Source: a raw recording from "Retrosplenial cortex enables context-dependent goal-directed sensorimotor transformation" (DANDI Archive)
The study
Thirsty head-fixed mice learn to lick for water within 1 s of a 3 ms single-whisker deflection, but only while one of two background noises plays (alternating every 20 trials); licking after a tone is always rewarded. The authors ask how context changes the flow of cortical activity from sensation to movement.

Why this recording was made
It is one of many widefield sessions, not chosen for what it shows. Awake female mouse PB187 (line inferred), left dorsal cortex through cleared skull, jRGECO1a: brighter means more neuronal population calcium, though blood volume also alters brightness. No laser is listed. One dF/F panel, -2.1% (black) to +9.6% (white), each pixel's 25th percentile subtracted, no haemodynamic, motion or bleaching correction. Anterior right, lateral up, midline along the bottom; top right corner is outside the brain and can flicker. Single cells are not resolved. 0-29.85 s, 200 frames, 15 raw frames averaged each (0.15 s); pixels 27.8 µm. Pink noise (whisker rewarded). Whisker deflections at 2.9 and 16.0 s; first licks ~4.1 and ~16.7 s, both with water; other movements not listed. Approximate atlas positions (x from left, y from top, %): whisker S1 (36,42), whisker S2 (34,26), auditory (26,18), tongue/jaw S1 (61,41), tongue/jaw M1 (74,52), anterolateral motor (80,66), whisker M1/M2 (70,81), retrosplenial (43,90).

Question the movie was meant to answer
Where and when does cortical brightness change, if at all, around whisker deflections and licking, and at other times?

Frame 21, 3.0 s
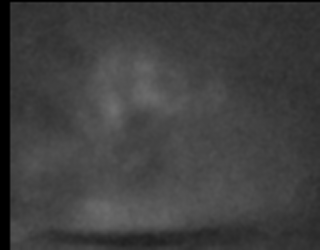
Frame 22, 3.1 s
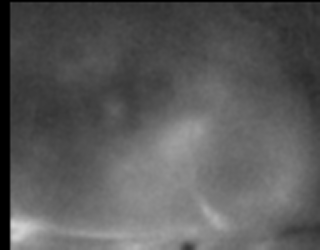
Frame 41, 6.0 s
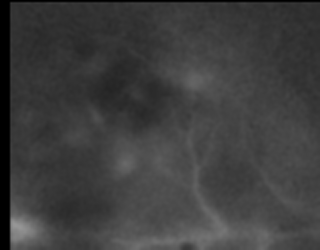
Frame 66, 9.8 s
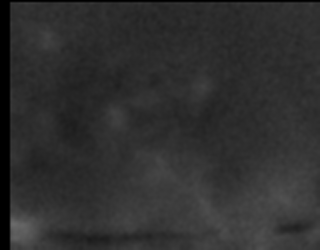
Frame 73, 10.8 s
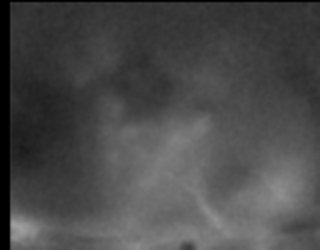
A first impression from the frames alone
Retrosplenial cortex repeatedly drops out in abrupt, bounded dips during quiet states, including just before both touches. Seen: retrosplenial cortex sinks far below its baseline at about 2.5 s and 15.3 s. It dips more mildly near 19.7, 20.3 and 21.1 s, then reaches the display floor at 27.6, 28.4-28.8 and 29.6 s. Several dips are sharply bounded, begin within a frame or two, and end when the limb/medial frontal state starts (3.1, 16.2, 21.3, 28.9 s). Known: blood-volume changes are usually slower than 0.15 s, and retrosplenial suppression has been reported around awake hippocampal ripples. Inference: these could be local off-states during quiet wakefulness. The two dips before touch may simply mean that trials start when the mouse is still. Displacement of the nearby sinus is the main alternative.

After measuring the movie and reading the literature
Retrosplenial cortex briefly dims in quiet mice
In 5 of 5 calcium recordings from three still, awake mice, a patch of cortex near the midline at the back of the brain briefly dimmed at least once (26 dips in 66 seconds); this looks like ordinary local fluctuation of activity that other areas share, and its cause was not tested.

What cannot be tested comes first. There were no raw frames to register, no reflectance signal, no body video and no electrical recording. The cause of the dimming is therefore inferred.

In this awake mouse a medial posterior patch, at the approximate atlas position of retrosplenial cortex, dims abruptly. The two clearest events, 2.25-2.85 s and 15.15-15.6 s, are bounded patches that reach the display floor. A detector comparing the patch with frontal and limb cortex finds 6 quiet dips and no brightenings in this movie. It does not confirm the 27.6-29.6 s events as local. There the wider field is low and vessels are dark, so slow blood-volume change or global decline is likely.

Dips occur in all 5 calcium movies, from three mice: 26 in 66 quiet seconds, 22 driven by the retrosplenial signal itself. The single tdTomato movie gives none in 19.8 stationary seconds, although all 131 injected dips of 1.3% are found there. My earlier detector was nearly blind in that movie, so the control counts only after this correction. One control mouse cannot rule out motion or blood in the calcium mice. The motion proxy was low for most frames of the two main dips, but high for several dips elsewhere. Box brightness alone, without the contrast, also dips in tdTomato.

The interpretation narrows. Brightenings number 15 against 26 dips, and only the main movie clearly favours dips. Visual (30 dips) and barrel cortex (25) fluctuate similarly, with more brightenings than dips. A discrete retrosplenial off-state is not shown; local two-way fluctuation fits. Dips do not reliably precede a global rise. Five of 16 trial starts follow an unusually low value; a shift test gives one-sided p = 0.028, but it includes the two events that prompted the claim. Trials also begin only after an imposed 2-5 s no-lick period.

Averaging 15 raw frames blurs onset and could alias a 3-5 Hz rhythm, but would not create a bounded dip lasting several frames. Mouse PB188 has enough 2-3.4 Hz power to leave aliasing open there.

The nearest paper opened is PMC9876570: in awake mice, voltage imaging shows ripple-linked deactivation strongest in agranular retrosplenial cortex. What remains here is a calcium example of single dips during task waiting, with no ripple evidence. The source-paper passages describe quiet-window correlations and averages, not these events. They use a 50 ms pre-trial baseline, which a dip might affect; I did not test that.

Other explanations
1. Sinus displacement or brain motion (about 5%). Against: one-sided soft patch, similar place in 3 mice, fine-texture proxy at the 4th-12th percentile in frames 17-19, 102 and 104. For: it was the 69th percentile at frame 103, 74th-80th at 19.65 and 20.4 s, and above the 90th at several dips in PB188 and two in movie rec_16214045. Registration of raw frames could not be done.
2. Blood volume (about 10% for fast dips; likely much of 27-30 s). No correction available. A fall of about 1% within 0.15 s argues against it.
3. General, not retrosplenial, fluctuation: supported. The same detector gives 30 dips/37 bumps in visual cortex and 25/36 in barrel cortex over five calcium movies. I fold this into the best explanation.
4. Decay after movement: explains part of the 14-15 s fall, not the bounded patch.
5. Aliased 3-5 Hz oscillation: 0.15 s averaging could alias it. Only 3% of contrast power is at 3.4-5 Hz in the 0.1 s movie, but PB188 has 32% at 2-3.4 Hz, so not excluded there.
6. Touch anticipation: trials need a 2-5 s no-lick window, so stillness is built in.

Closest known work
PMC9876570 (opened by passages) is nearest: awake mice, widefield voltage; deactivation around hippocampal ripples is strongest and fastest in agranular retrosplenial cortex, while glutamate rises. Same: area, polarity, awake and motionless around events, sub-second scale. Differs: ripple-triggered averages and voltage. Left as new: single dips in population calcium during task waiting periods, without any ripple evidence.
PMC12894671 (opened by passages): spontaneous 5 Hz bouts in visual cortex, with evoked co-occurring RSC oscillations, voltage. Differs: rhythmic and faster.
PMC12358812 (opened by passages): cortical GABA imaging, highest GABA amplitude in quiet wakefulness; no discrete RSC dips in the passages.
Abstract only: PMC5444901 (up/down states in quiet wakefulness), PMC5401891 (slow waves also in resting wakefulness), PMC7096182 (largest ripple modulation in RSC).

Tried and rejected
Checks: global-corrected threshold and spatial band-pass detectors, swamped by post-movement decay, stray light or bright-spot surrounds. Checks detector: an unlimited prominence window with a width limit suppressed dips near large swings and dropped the visible 15.45 s event. Injection showed it nearly blind in tdTomato (9 of 131-type test: 9 of 93 at 1.3%), so its zero there was not evidence; its 'quiet' mask also fell on tdTomato movement, where brightness drops. A check fixed both, with laser and splice frames removed. A check's reference-free detector (box brightness alone, no contrast) finds 8 RSC 'dips' in tdTomato and similar numbers in every area, so absolute brightness alone does not isolate the effect. Dips predicting movement: no support. Repeated frames: none. Projection/averaging: clip is one plane, no projection; each frame averages 15 raw frames and smooths by 0.8 px, which cannot make a bounded multi-frame dip but blurs onset and may alias rhythms. The 25th-percentile subtraction sets the zero only. One 30 s excerpt per movie limits any rate claim.

